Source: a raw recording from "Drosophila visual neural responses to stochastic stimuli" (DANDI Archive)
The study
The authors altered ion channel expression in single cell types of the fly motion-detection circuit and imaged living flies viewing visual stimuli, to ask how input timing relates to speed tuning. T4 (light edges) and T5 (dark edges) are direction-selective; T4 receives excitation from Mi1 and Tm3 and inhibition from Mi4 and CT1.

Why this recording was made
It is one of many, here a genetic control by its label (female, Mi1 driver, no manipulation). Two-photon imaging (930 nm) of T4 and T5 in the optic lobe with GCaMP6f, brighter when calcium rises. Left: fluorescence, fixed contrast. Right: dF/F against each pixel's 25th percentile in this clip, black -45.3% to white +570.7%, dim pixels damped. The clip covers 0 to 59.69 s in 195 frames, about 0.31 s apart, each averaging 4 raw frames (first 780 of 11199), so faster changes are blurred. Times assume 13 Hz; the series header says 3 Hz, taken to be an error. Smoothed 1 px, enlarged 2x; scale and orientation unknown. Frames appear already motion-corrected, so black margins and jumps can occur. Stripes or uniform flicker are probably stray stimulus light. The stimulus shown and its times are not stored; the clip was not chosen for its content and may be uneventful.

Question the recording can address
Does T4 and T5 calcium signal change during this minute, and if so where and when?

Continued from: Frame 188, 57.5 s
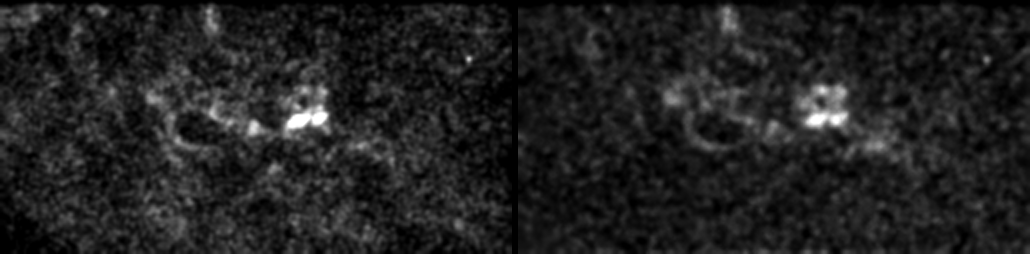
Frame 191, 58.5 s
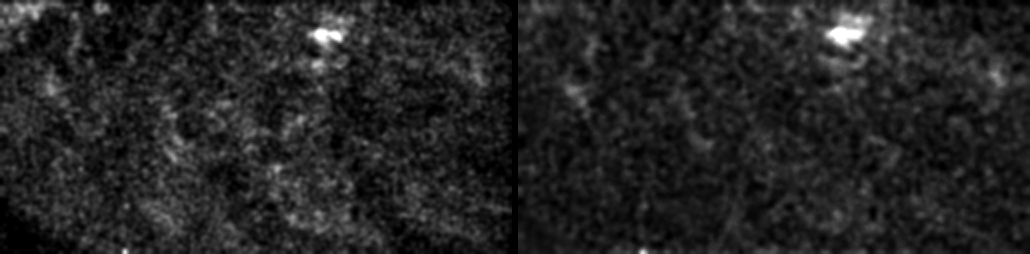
The sixth T4/T5 response is a travelling wave, moving on from the mid-tissue ring toward the nearest edge of the view in about 1 s. The ring's brightest pair dims by 57.8 s as the swelling just beyond takes over. By 58.2 s a loop of branches farther on is active, and by 58.5 s only a compact site near the border is strong, with the loop's near side faintly raised behind it. The curved process beside the path keeps its place as it fades, so sideways drift is an unlikely cause. An edge driving successive columns fits better, and the ring was one stage of the wave, after the outer patch and the oblique neurite.

The wave retraces the first response closely: the same sites are recruited in the same order about 48 s later. It also runs the way of the third wave and against the fourth and fifth. Such close repetition suggests that the same stimulus returned, probably an edge moving opposite to the one behind the inward waves, and that the same cells answered it.

The separate border process peaks at 57.8 s and is nearly quiet by 58.5 s, when weak sites appear on both flanks, possibly other columns.

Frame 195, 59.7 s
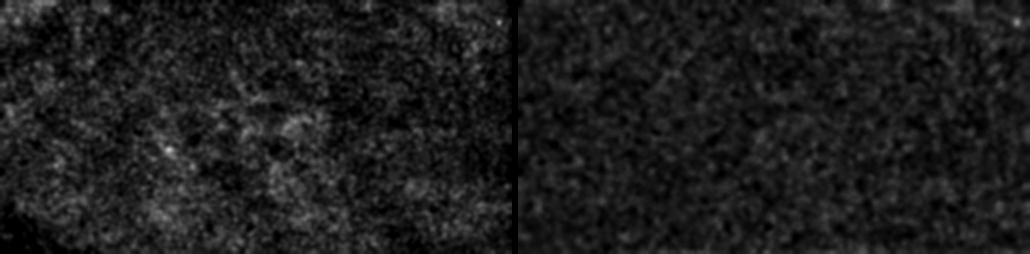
The sixth T4/T5 wave runs off the edge of the view, and the population returns to rest just under 3 s after the outer patch first lifted. At 58.8 s the compact site that led at 58.5 s has dimmed to a moderate glow while several separate sites at the border become strongly active. Only one of these stays bright at 59.1 s; it is faint at 59.4 s and quiet by 59.7 s. A thin process far from the path keeps its place at 58.8 s, so an edge reaching further columns explains this last step better than drift. The first wave left the view at the same border with the same timing within the response. The lone survivor was probably driven last, or clears calcium more slowly. The flanking sites fade by 59.1 s without passing activity on.

Mid-tissue neuropil remains visible at baseline dF/F, so the silence is real. The minute therefore holds six main responses separated by rest: three outward waves, two inward waves and one sustained row. Without stimulus times, neither direction preference nor Mi1's contribution can be read from them.

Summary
T4 and T5 neurons compare light-edge and dark-edge signals from neighbouring points in visual space. Depolarisation by their preferred motion lets calcium in, which GCaMP6f reports. In this fly, labelled as an unmanipulated control, the population was mostly quiet for about 8 s, then gave six main responses.

The first (8.6 to 11.7 s) marched from an outer cluster through mid-tissue neurites and off the edge of the view. The second (12.6 to about 16.5 s) was a row of sites active together for over 2 s. The third (20.9 to about 24 s) followed the first wave's course through an arch and a mid-tissue group. After a long quiet period, the fourth (35.7 to about 39 s) and fifth (about 47.7 to 49.8 s) ran the opposite way, inward from the border. A weak, brief rise at 39.7 to 40.3 s followed the fourth. The sixth (56.9 to 59.4 s) retraced the first at the same sites and in the same order, 48 s later. Stepwise recruitment probably reflects edges crossing retinotopic columns, followed by loss of drive and calcium clearance.

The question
Yes: calcium signal changes clearly during this minute, in six episodes of roughly 2 to 4 s separated mostly by rest; only about a second divides the first two. It changes in discrete neurites and swellings, mainly mid-tissue and toward one border, with weaker distant groups. The border cluster at 35.7 s and the branched mesh at 48.6 s show strong responses; 19.7 and 59.7 s show rest. A slow glow that changes about equally in bright and dim tissue between the quiet periods near 18, 30 and 43 s is probably stray stimulus light and should not be read as calcium.

The movie answers where and when within the view clearly, but only partly in cellular terms. T4, T5, layers and individual cells cannot be distinguished, and possible small focus shifts make weak changes uncertain. Without stimulus times, neither direction or speed tuning nor Mi1's role can be read.

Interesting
1. Activity takes opposite courses along one axis: responses one, three and six run outward, four and five inward. In each direction two waves come 12 s apart, and the first returns after 48 s, as a repeating stimulus cycle would produce. The stray glow is higher after the first and fourth waves, lower after the third and fifth, and rises again with the sixth. The pairs may therefore be light then dark edges moving the same way, driving mainly T4 and then T5, which prefer light and dark edges respectively (PMC7069908). I am confident of the courses and of the repeat, but not of the cause. Aligning the stimulus record and mapping preferred direction and contrast at each site would test it.

2. Separated groups respond in the same episode with different timing, as at 21.2 to 22.8 s and 48.6 to 49.5 s, and one border patch rises only with the third and fifth waves. They could be dendrites and terminals of the same cells, different layers, or T4 and T5. The separation is clear, the identity a guess. Sparse labelling with an anatomical stack, plus light-only and dark-only edges, could distinguish them.

3. Most sites in a wave are active for about 0.6 s and return close to baseline, which suggests transient drive and efficient clearance. A few do not: one compact site stays raised from 8.9 to about 15.4 s and again from 37.2 to about 41 s. Sustained input or slow clearance could explain it. I am moderately sure, since focus was not recorded. Faster imaging with a calcium-insensitive reference, and parallel voltage imaging, would separate drive from clearance.

